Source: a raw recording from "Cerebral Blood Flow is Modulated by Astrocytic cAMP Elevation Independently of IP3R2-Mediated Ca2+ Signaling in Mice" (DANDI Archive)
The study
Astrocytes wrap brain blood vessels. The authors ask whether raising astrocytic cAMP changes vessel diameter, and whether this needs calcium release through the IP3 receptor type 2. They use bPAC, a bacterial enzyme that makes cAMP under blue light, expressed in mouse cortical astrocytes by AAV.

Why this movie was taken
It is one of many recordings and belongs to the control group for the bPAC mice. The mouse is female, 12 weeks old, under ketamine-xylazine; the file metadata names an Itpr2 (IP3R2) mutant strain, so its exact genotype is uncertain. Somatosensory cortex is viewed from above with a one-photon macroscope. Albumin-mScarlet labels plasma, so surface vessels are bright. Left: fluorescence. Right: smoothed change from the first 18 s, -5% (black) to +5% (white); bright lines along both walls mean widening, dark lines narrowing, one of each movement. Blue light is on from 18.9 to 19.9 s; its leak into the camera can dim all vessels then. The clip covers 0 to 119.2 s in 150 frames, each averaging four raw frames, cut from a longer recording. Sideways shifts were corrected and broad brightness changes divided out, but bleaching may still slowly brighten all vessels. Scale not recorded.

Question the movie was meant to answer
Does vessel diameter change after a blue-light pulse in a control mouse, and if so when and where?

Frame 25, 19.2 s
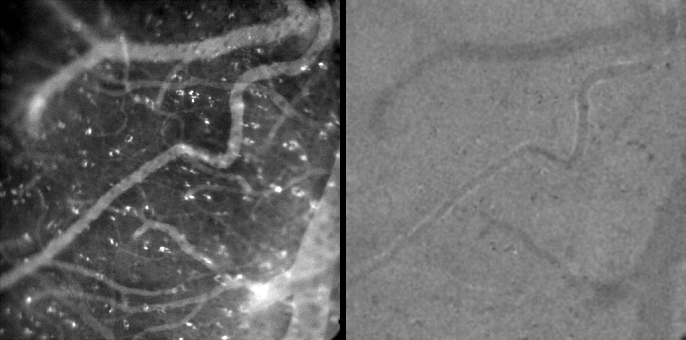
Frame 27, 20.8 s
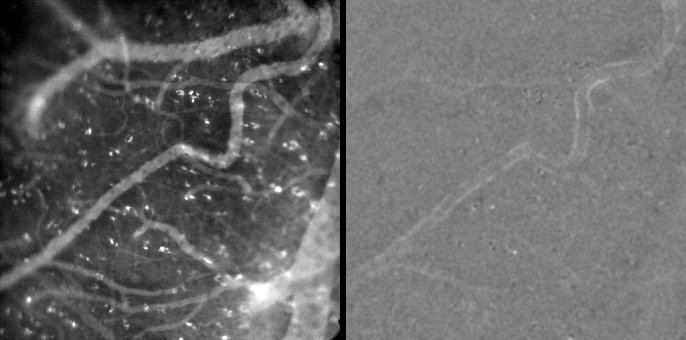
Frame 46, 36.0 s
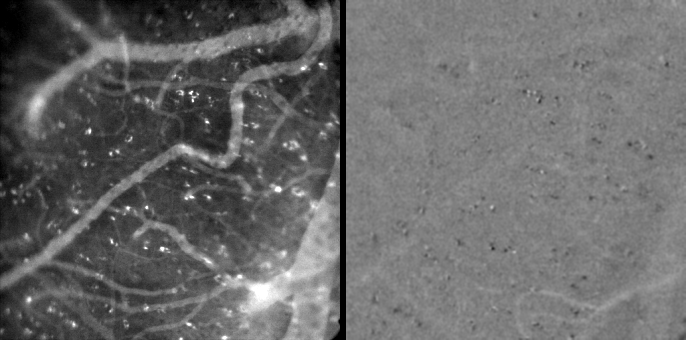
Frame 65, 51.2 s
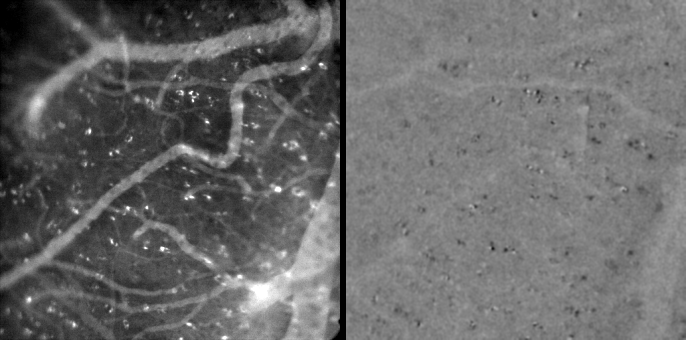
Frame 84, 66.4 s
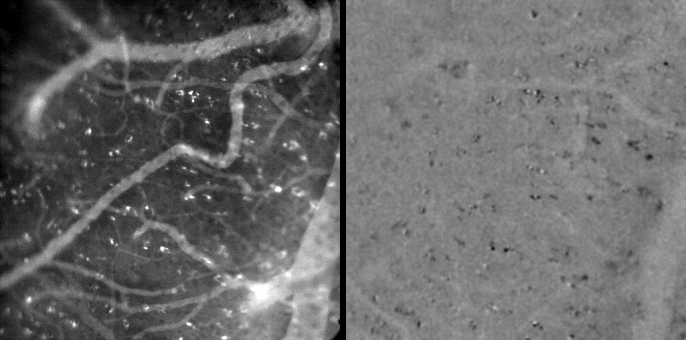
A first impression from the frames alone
Plasma-rich blood repeatedly passes through a looped vessel toward the vein. The loop is visible in the map at 27.2 and 33.6 s. At 36.0 s the loop and the path across the vein are both bright, and at 36.8 s the loop is fading while the path persists. The two arms brighten again at 57.6 s, and the notes record the path peaking at 59.2 s as the arms fade. The same loop-then-path order twice suggests an intermittent column of red-cell-poor blood moving in one direction. The path crosses the vein's outline, so a dural vessel above the cortex is a reasonable guess. Intermittent plasma skimming in a low-flow vessel would produce such slugs, but diameter change cannot be excluded in so thin a vessel.

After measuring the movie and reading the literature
Brightness slugs flow through a hidden looped vessel
In one anaesthetised mouse, small brighter parcels, perhaps blood with fewer red cells, move one way within about two seconds through a nearly invisible looped vessel and along a path across a large vein.

Three tests the full claim needs could not be run: red-cell imaging, depth, and diameter of a vessel about 5 px wide. What the slugs contain and where the vessel lies are therefore inferred.

What is seen is clear. A vessel enters from the bottom edge, splits into two arms that rejoin, and continues as a wider path across the large vein. It is almost absent from the mean image and its arms cut across pial vessels. Two events stand out in 150 frames (z up to 3.0 and 6.1), and in both the loop peaks before the path. Weaker fluctuation follows the same order: path lags the arms in 7 of 7 windows, including before the light pulse. Delay rises along 19 bins from -0.65 to +1.28 frames.

Against this, the lower arm, bottom branch and left feeder show no resolved lag, and the path's own three segments are not ordered by centroid within event 2. Frames last 0.8 s, so local speeds are not reliable; only direction and overall delay are.

Could processing have made it? Averaging four raw frames and subtracting a running median treat all pixels alike, so neither creates delays. Smoothing makes neighbouring bins alike and flatters the rank correlation. A projection of overlapping vessels can mix signals, which is why stream-in-vein and overlying vessel are hard to separate. The left panel and a cross-spectral estimate give the same order, and motion is at most 0.04 px. The clip holds only part of the recording, so event frequency is unknown.

Flow-carried plasma variation is the best reading. A warning comes from the arteriole in the same movie: it brightens across its whole lumen without ordered delay (rho 0.11) and weakly in step with the loop. Whole-lumen brightening alone is not proof of transport, and a shared upstream cause may set the timing.

All five other movies contain ordered tracks, 11 of 11, but these were chosen after seeing the maps and some lags are very small; by point pairs 11 of 14 were clear. They were not tested against diameter waves, so I claim only ordered brightness lags there.

The dural reading is about 65% likely: near-constant width across the vein and signal at its far edge favour it; the tributary edge speaks against. The nearest opened paper times red cells between two points in capillaries. The source paper could not be found, and ten searches cannot exclude earlier reports. A depth stack with line scans would settle both open points.

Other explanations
- Diameter wave in a thin vessel: about 10%. For: wall lines cannot be resolved at about 5 px, and whole-lumen brightness change is not by itself proof of transport, since the arteriole in this movie shows it without ordered lag (rho 0.11 over 27 bins; segments -0.32 to 0). Against: ordered delay of about 1.5 s, abrupt tail.
- Unmixed stream inside the pial vein, rival to the dural reading only: about 35%. For: follows the tributary's edge and a dark strip in the vein. Against: reaches the far edge at near-constant width.
- Shared arterial drive, contributing to timing: about 25%. The arteriole correlates with the loop at r 0.34-0.46 near zero lag. It does not explain the delay along the track.
- Motion, focus, bleaching, light pulse or processing artefact: under 2%.
- Passing cells: under 5%; they should dim plasma signal.

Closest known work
Nearest opened: PMC9606131 (passages read). Same label class; red cells are dark stripes and speed comes from the lag between two points on one capillary. It differs in using two-photon at up to 220 Hz on single capillaries. Left as new: natural fluctuations in 1.25 frames/s one-photon images showing direction in a hidden vessel tree.
- PMC10487464 (passages read): thinned skull, macroscope, albumin-mScarlet, dural vessels visible; arteriole diameter only.
- PMC7571285 (passages read): uneven red-cell partitioning in artificial networks.
- PMC6277127 (passages read): modelled plasma skimming in mouse cortex; not travelling slugs.
- PMC3938546 (passages read): dural and cortical vessels separated by depth; drug responses.
- PMC12698288 and PMC4332216: passages read, nothing matching.
- PMC28114 (Kleinfeld 1998): could not be opened.

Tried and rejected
- Motion and focus: too small in the event windows.
- Only the two events carry the order: rejected, 7 of 7 windows agree.
- Map processing or lag interpolation: left panel and cross-spectrum agree.
- Light pulse as cause: the lag exists before it (0.93 frame, frames 6-22).
- Left feeder as source: no usable lag.
- Arteriole widening as driver: width correlates r = -0.28 with the loop, by a crude measure.
- Point pairs without a usable lag: other2 c, other6 b, other3 b.
- Negative control: the arteriole track in this movie gives no order (rho 0.11), so the method does not impose order on every vessel.

